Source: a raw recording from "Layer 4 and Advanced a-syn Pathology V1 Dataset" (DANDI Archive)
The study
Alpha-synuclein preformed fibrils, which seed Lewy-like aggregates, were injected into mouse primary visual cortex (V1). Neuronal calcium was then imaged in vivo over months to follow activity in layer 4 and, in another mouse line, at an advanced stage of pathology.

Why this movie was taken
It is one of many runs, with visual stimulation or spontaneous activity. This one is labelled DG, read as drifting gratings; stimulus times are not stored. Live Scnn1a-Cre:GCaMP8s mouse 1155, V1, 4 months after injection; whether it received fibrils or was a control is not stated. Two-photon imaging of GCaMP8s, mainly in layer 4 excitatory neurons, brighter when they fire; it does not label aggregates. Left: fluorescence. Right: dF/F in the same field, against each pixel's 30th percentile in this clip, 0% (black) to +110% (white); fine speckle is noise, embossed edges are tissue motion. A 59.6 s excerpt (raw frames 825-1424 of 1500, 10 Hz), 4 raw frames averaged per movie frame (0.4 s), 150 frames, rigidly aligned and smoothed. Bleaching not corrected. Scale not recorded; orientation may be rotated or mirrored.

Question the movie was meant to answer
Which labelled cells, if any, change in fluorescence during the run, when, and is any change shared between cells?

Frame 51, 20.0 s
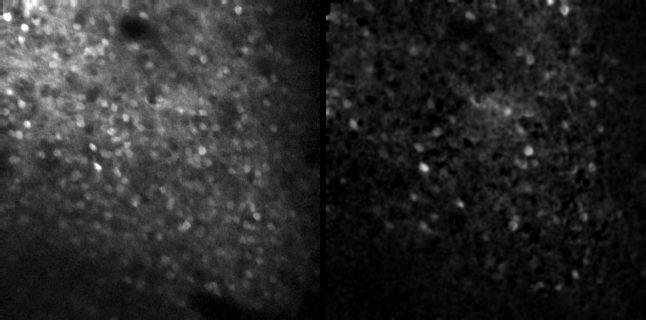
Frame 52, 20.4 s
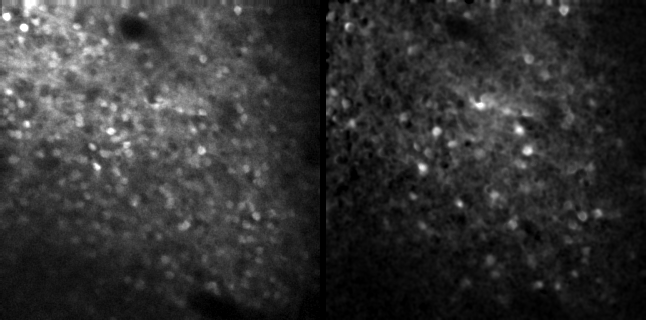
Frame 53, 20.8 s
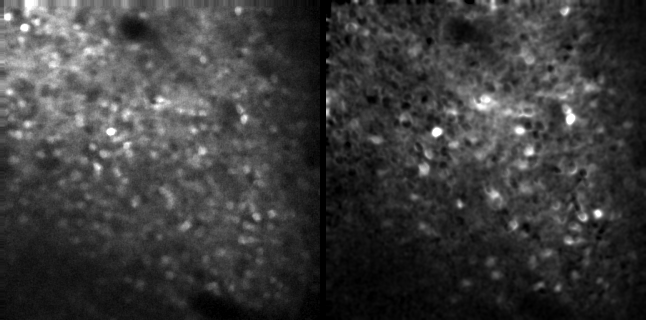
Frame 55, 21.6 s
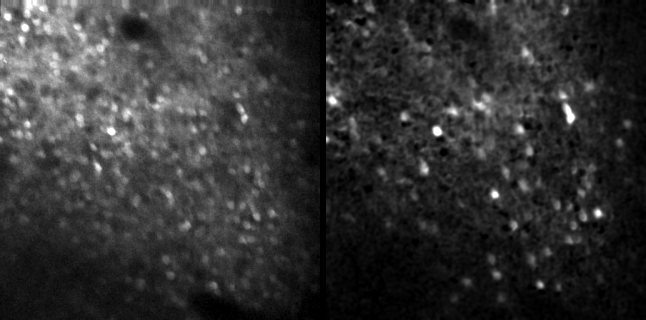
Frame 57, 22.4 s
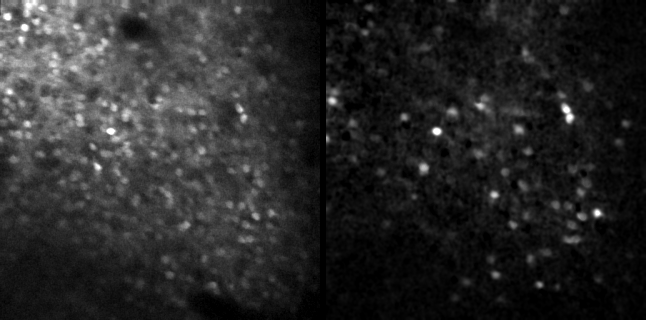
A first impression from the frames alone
Active set goes quiet about a second before the tissue moves and a new set lights up. Seen: from 18.0 to 19.6 s, 14 of 18 active neurons lose more than half their signal while resting cells stay in place and neuropil barely changes. Embossed motion edges appear at 20.0 s, about thirteen somata step up at 20.8 s, and neuropil peaks at 21.2 s. Established: locomotion and arousal change V1 gain. Inference: a state change may silence the current ensemble before overt movement and then reset which cells fire. It happens only once here, so chance or a stimulus ending at the same time remains open.

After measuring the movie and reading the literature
Pre-movement hush coincides with a 4-second activity rhythm
In one movie, 14 of 18 active visual-cortex cells dimmed before the tissue shifted and 25 others lit up, but the dimming fell on the trough of a 4-second rhythm found in visual-stimulation runs and not in two spontaneous runs, so a stimulus cycle is a better guess than a silence that prepares movement.

The test that would settle this cannot be run: stimulus, wheel and pupil logs are absent. The nearest substitute, averaging over other motion onsets, had enough active cells in only two of nine further cases; neither showed the drop (0.20 and 0.00).

The first reader saw real events. Of 18 layer-4 cells active at 18.0 s, 14 lose more than half their signal by 19.6 s while neuropil stays flat. Focus does not explain it: the image still matches its template and low-activity cells hold their brightness. Edge pixels replicated by alignment show the tissue essentially still until 19.6 s, then displaced by 2 px at 20.0 s and 5 px at 20.8 s. Twenty-five cells then switch on, two from the old set, and neuropil peaks at +31%. Two amendments: the decline starts at 17.6 s and is gradual, and sub-pixel jitter returns from 18.4 s.

The proposed meaning is not supported. With the event excluded, population activity has a 4.0-s rhythm beyond an autoregressive null (p=0.003). Population activity shows it in four of four grating runs, one marginally (p=0.0455), and in neither spontaneous run; phases agree on the raw recording clock (p about 0.01). The decline runs from the usual peak to the usual trough, and recovery begins where activity usually rises. Mean activity falls over this half-cycle in 12 of 14 cycles, four times by more than here. That the rhythm is the grating sequence, and the turnover of cells a change of grating, is inference.

Several measurements cut the other way. One grating run's neuropil lacks the rhythm (p=0.14), some other low points fall off phase, and a random event would match the phase about one time in five. The per-cell drop, recruitment and neuropil rise are the largest of 14 cycles, so the rhythm alone is not enough. Movement or arousal on the upswing is a natural reason for the large recovery, since locomotion modulates layer-4 cells during visual stimulation (PMC5030095), but it is untested here.

One lead survives. At a motion event in a second run of the same mouse, 10 of 15 matched new-set cells rise by more than 0.1 against 35 of 152 others (p=0.0004 against variability-matched cells). The set stays flat at 2.2-2.5 px of displacement and outlasts the shift, so displacement alone is an unlikely cause, though axial motion is not excluded. That is two events in one mouse.

Frame averaging and excerpting were the same in spontaneous runs, so they do not create the rhythm, but they blur onsets by about 0.4 s. Fibril status is unknown, so nothing here bears on pathology.

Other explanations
1) Pre-movement silencing by a state change: about 10%. For: the drop precedes the 20.0-s shift, is not focus drift, and its per-cell size is the largest of 14 cycles. Against: 1 event; drop 0.20 and 0.00 at the only two other onsets with enough active cells; it falls on the rhythm.
2) Movement or arousal began earlier, marked by jitter at 18.4-19.2 s: about 8%. For: jitter rises after several quiet seconds. Against: similar jitter is common in the clip and the decline begins first.
3) Chance coincidence of ordinary transient decay with movement: about 10%. For: comparable drops at frames 8 and 57, and choosing active cells biases toward decline. Against: median drop for any frame is 0.19.
4) Focus drift hides the old cells: about 2%. Against: checks.
Separate from these, for the second half only: the new set is mainly a displacement artefact, about 12%. For: same-direction shifts in both runs; template match falls to 0.92. Against: in run 16238946 the set is flat at 2.2-2.5 px (0.02-0.10), peaks 0.8 s after displacement does, and stays at 0.21 when displacement is 0.9 px; outside events, displaced frames raise it by only 0.04-0.05 (few frames above 1 px).

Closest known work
Nearest opened: PMC5030095 (passages read). Two-photon imaging in V1 layers 2/3 and 4 of awake mice; locomotion modulates excitatory and inhibitory cells during visual stimulation, with no significant layer difference. Same: state-linked change in layer 4. Differs: locomotion recorded; no quieting before movement in the passages read. Left as new: only a possible pre-movement dimming (1 event) and a movement-linked set recurring in 2 runs of 1 mouse.
PMC8643497 (passages read): fibril-seeded mice, somatosensory layer 2/3, increased spontaneous activity, whisking response and synchrony. Same: disease model and behavioural state. Differs: area, layer, phenomenon.
PMC5519560 (not opened; abstract opening seen): moving gratings strongly modulate V1 neuropil. Same: stimulus-driven neuropil. Differs: layer 2/3, other indicators.
PMC5289925 (not opened; abstract opening seen): stable, distinct locomotion modulation of single V1 neurons over 14 days. Same: resembles the recurring movement-linked set. Differs: tracked over days.

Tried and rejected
- Focus drift: rejected.
- Earlier motion from edge pixels: only 1 px at 18.8 s before 20.0 s.
- Motion-triggered average over 10 onsets in 6 movies: no consistent decline; underpowered.
- Grating order aligned between two runs of mouse 1155: weak peaks at offsets 5 and 21 trials (mean r 0.17), no null run, not used.
- Adjacent-cycle similarity as proof of grating identity: rejected; spontaneous runs are similar (0.40, 0.44; grating runs 0.36-0.50).
- Processing artefacts: the same frame averaging and cropping were applied to the spontaneous runs, which lack the rhythm, and the surrogates had the same high-pass filter. Averaging to 0.4 s blurs onsets by about a frame; excerpting leaves only 15 cycles; rigid alignment leaves non-rigid and axial motion in the event frames.
- Corrected from my first draft: 4, not 5, cycles fall further than this one; one trough is at 44.0 s.
- First motion script failed, first ROI run returned nothing; both redone.

